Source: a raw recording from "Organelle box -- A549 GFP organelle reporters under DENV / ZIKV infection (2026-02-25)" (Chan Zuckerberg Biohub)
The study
Live human lung adenocarcinoma A549 cells, each well carrying one GFP-tagged organelle marker, were imaged in 3D on a spinning-disk confocal in two uninfected wells, one Dengue-infected well and one Zika-infected well, to record organelles and cell state over time.

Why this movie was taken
It is one uninfected control field (well B4) of the ATP1B3 set, which has 17 control, 9 Dengue and 9 Zika fields; nobody chose it for an event. Left: GFP-ATP1B3, a plasma membrane marker, as a maximum projection that may not span the whole cell depth, shown at gamma 0.7 with fixed contrast; the brightest parts can saturate. Right: label-free phase, one plane, reconstructed from brightfield. Scale 0.352 µm per pixel. There are only four frames, at 0, 6, 12 and 18 h after the first, so cells can move, divide or detach unseen between them. Filming began a few hours after virus was added to the infected wells; this well received none. Bleaching, drift and focus are not corrected. Fields of one well may overlap and are not independent replicates.

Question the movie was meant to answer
Without virus, what do the cells' number, shape and arrangement and the ATP1B3 signal look like over 18 h, as a baseline for the infected wells?

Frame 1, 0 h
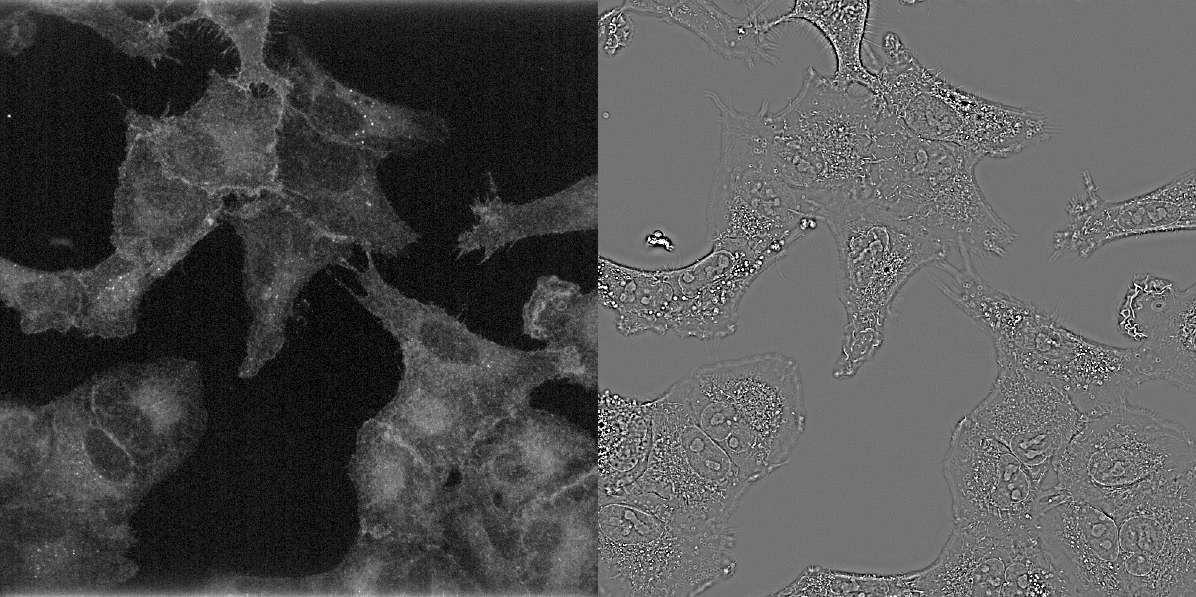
These A549 cells, an epithelial-like line from lung adenocarcinoma, are in a spread, subconfluent state: flat islands joined by thin bridges, with open substrate still available for migration and division. ATP1B3 is the β3 subunit of the Na⁺/K⁺-ATPase. From other work, β subunits help the catalytic α subunit fold, leave the ER and reach the surface, where the pump exports three Na⁺ for two K⁺ per ATP, sustaining ion gradients and cell volume.

GFP-ATP1B3 covers the cell surfaces and outlines fine protrusions. It strengthens along cell contacts, where two membranes meet and stand partly edge-on, and in the folded, probably ruffling margin of a cell at the right. Nuclei appear as dim ovals in several cells. The diffuse glow beside others could be pump subunits in the ER or Golgi, or membrane over a thicker cell body; scattered puncta are probably endosomes or other trafficking vesicles.

Phase shows intact nuclei with prominent nucleoli and granular cytoplasm, and no obvious rounded mitotic cells. Tapered cells with spiky ends suggest traction or retraction, but one frame cannot give direction. The next 18 h will show how far growth, movement and marker level change without virus, the baseline for judging Dengue or Zika effects.

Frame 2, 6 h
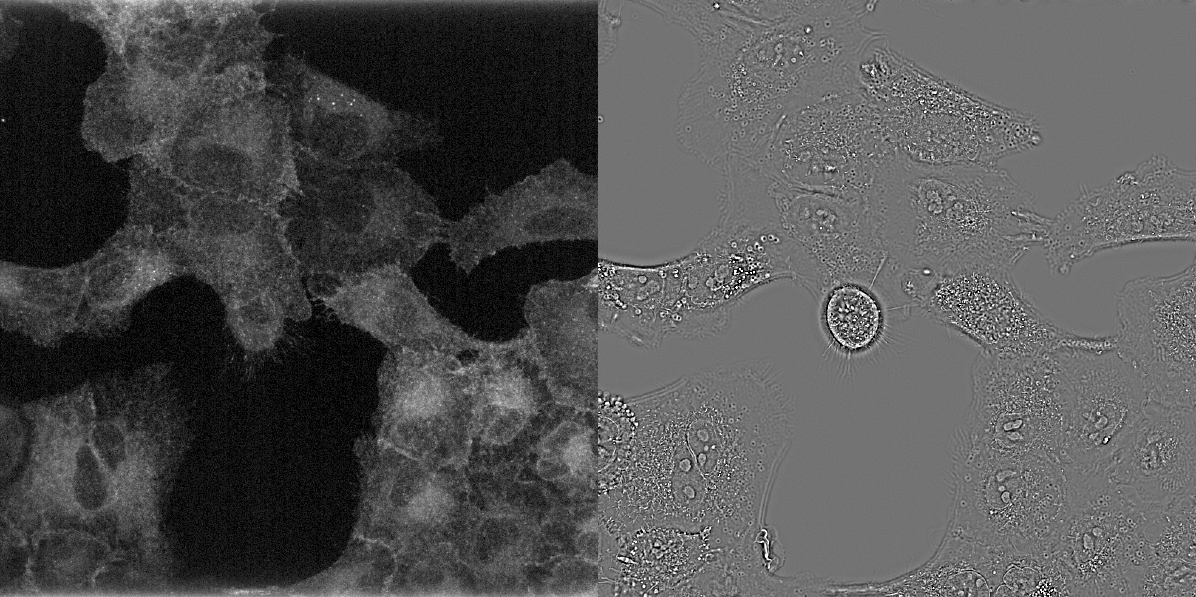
The islands are knitting together by migration and spreading, and one cell has probably entered mitosis. At the free edge of the upper island, near the tapered cell seen at 0 h and possibly that same cell, a cell has rounded into a refractile, granular ball about 20 µm across. Fine fibres radiate from it onto the substrate, and GFP-ATP1B3 marks both its surface and the fibres. In other cultured cells, mitotic rounding combines cortical actomyosin tension with osmotic pressure, while retraction fibres keep the cell loosely anchored (PMC7423972). No chromosome plate is resolved, so early mitosis or a detaching, dying cell remains possible.

Broad cells now fill the top of this island, and the formerly separate cell at the right touches it through spiky protrusions. The folded margin nearby has flattened, supporting a transient ruffle. ATP1B3 remains at surfaces and contacts, and the glow beside nuclei in the right-hand group is brighter than at 0 h, perhaps a secretory pool or thicker cytoplasm. Several contacts in the upper island look less sharply outlined. The cells have rearranged and flattened there, and phase detail is softer too, so a focus change may contribute; pump loss is not implied.

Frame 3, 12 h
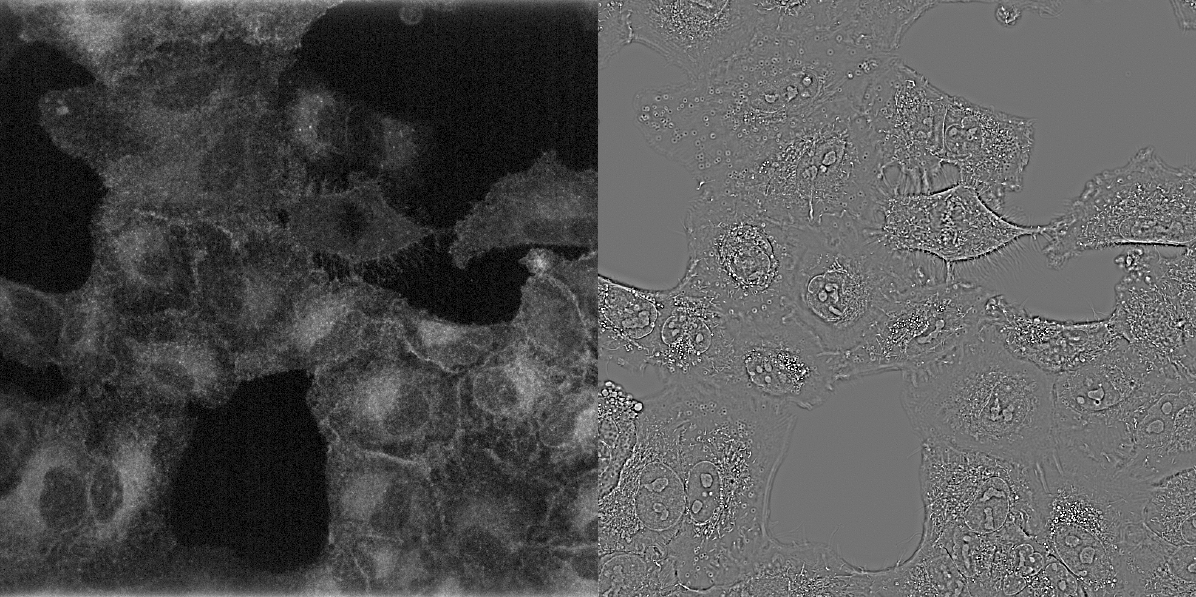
A cell in the upper island is now dividing as the separate islands merge into a more continuous sheet. Just below the upper-right edge of the island, a formerly broad cell has contracted without fully rounding. It has no visible nucleus; instead rod-like bodies line up across its middle between clear, granule-free zones, and GFP-ATP1B3 membrane is excluded there. This is most likely a metaphase plate with the spindle on either side. ATP1B3-positive retraction fibres still tether its edges, so the cell keeps a spindle-like, anchored shape while it divides.

Respreading and migration have raised cell cover from about 60% to 71% of the field. The ball seen at 6 h has gone, and flat cells with intact nuclei occupy its former place, closing the upper part of the gap and joining the left, upper and right groups. That favours completed mitosis over death, but the daughters cannot be identified and the cell could have detached unseen. Two adjoining cells now sit where the tapered upper-right cell was, probably another division missed between frames.

GFP-ATP1B3 still marks contacts. A broad glow beside several nuclei is clear, notably in a pair of cells at the lower left, but its strongest areas are no brighter than at 6 h. It fits pump subunits in the ER or Golgi, although cell thickness could contribute.

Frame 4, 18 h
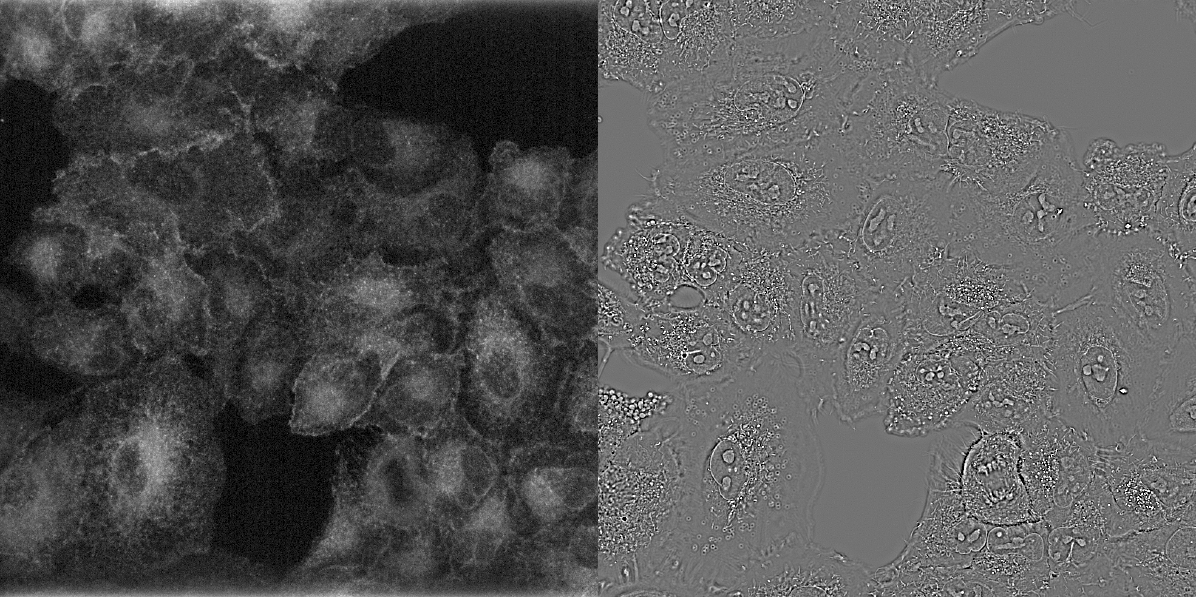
The uninfected cells are still dividing as they fill the field, now covering about 83% of it against 71% at 12 h. Beside the lower gap, a cell has drawn in and is in anaphase: two facing rows of condensed chromosomes lie about 11 µm apart with a clear spindle zone between them. Fibres still span from its edge to the substrate it has withdrawn from.

Flat cells now fill the gap beneath the cell that held a plate at 12 h. In its place two flat cells, each with a nucleolated nucleus, flank the old plate on opposite sides, and both carry weak GFP-ATP1B3 as it did. They are probably its daughters, respread after an unseen division, though neighbours could have moved in.

The lower gap shrinks by about a third. The broad cell on its left advances some 10–19 µm, cells come in from above, and the lower right corner creeps inward. The upper right border instead draws back where the anaphase cell retracted, so division can briefly reopen ground that spreading has gained.

GFP-ATP1B3 outlines some upper contacts sharply, but these join newly arranged cells, and contacts overall are little more distinct than at 12 h. Granular signal around some nuclei, strongest in the broad cell left of the gap, probably marks secretory or endosomal pools. Without virus there is no obvious widespread death or marker loss.

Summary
These uninfected A549 cells turn separate islands into a nearly continuous sheet by spreading, crawling and dividing. Cell cover rises from about 54% of the field at 0 h to 60, 71 and 83% at 6, 12 and 18 h. At 6 h one cell has rounded into a ball tethered by fibres, probably in early mitosis. At 12 h flat cells occupy its place, the upper, left and right groups connect, and another cell holds a probable metaphase plate. By 18 h two flat cells, probably its daughters, flank the site, and a further cell beside the lower gap is in anaphase. That gap narrows from its top, from the broad cell at its left and in its lower right corner, while its upper right border draws back where the anaphase cell retracted.

ATP1B3, the Na⁺/K⁺-ATPase β3 subunit, stays at surfaces, protrusions and many contacts throughout. From other work, β subunits act as chaperones for the catalytic subunit and bring it to the membrane, where the pump maintains ion gradients (PMC8192048). A glow beside nuclei is present in some cells from 0 h and varies from cell to cell; pump activity is not measured.

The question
Partly answered. Cells become more numerous, from roughly two dozen at 0 h to the upper thirties at 18 h counted by eye including edge cells; division is seen, and entry from outside could add to it. Tapered, bridging shapes at 0 h largely give way to broad or closely packed cells by 12 and 18 h, with open ground remaining. Rounding, contraction on retraction fibres and mitosis are therefore part of the control baseline, as is a cell loaded with refractile vesicles at the left edge in every frame. ATP1B3 persists at surfaces in all four frames, and contacts are most sharply outlined at 0 h. The typical signal over cells falls by about a sixth, which spreading, bleaching or focus could explain. Three other uninfected fields, one from this well and two from the other, also fill in (50 to 70%, 53 to 94% and 37 to 71% cover), without a sustained fall in typical signal. Six-hour gaps hide cell fates, and these few fields cannot show a virus effect.

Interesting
1. Perinuclear ATP1B3 varies between cells without a steady rise across the field: the brightest patches are about as strong at 6 h as later. The broad cell left of the lower gap is the main exception, brighter at 18 h than the cells there before. It could reflect more synthesis, slower export or endocytosis, or simply thicker cytoplasm. I am fairly sure of the pattern, not of its cause. Co-staining ER, Golgi and endosomes, with surface labelling and full-depth stacks, would separate these.

2. The rounded or dividing cells are not brighter in ATP1B3 than flat cells, although rounding should stack membrane in depth. The balls at 6 h and 18 h are dimmer than most of their flat neighbours, and the 12 h cell is about as dim as the flat cell in its place at 6 h. Surface pump could be redistributed, the projection may miss the cell top, or these may simply be weak expressers. Confidence in the cause is low. Full-depth imaging with a DNA dye and a general membrane dye would test it.

3. The lower gap closes unevenly between 12 and 18 h: its left and upper borders advance while the upper right withdraws with a dividing cell. Neighbouring cells may crawl independently rather than contract a shared actin cable; in other epithelia both mechanisms coexist, with crawling favoured in large gaps on adhesive ground (PMC4510701). I am confident of the unevenness, unsure of the mechanism. Minute-scale actin and myosin imaging, with Arp2/3 or myosin inhibition, could distinguish them.

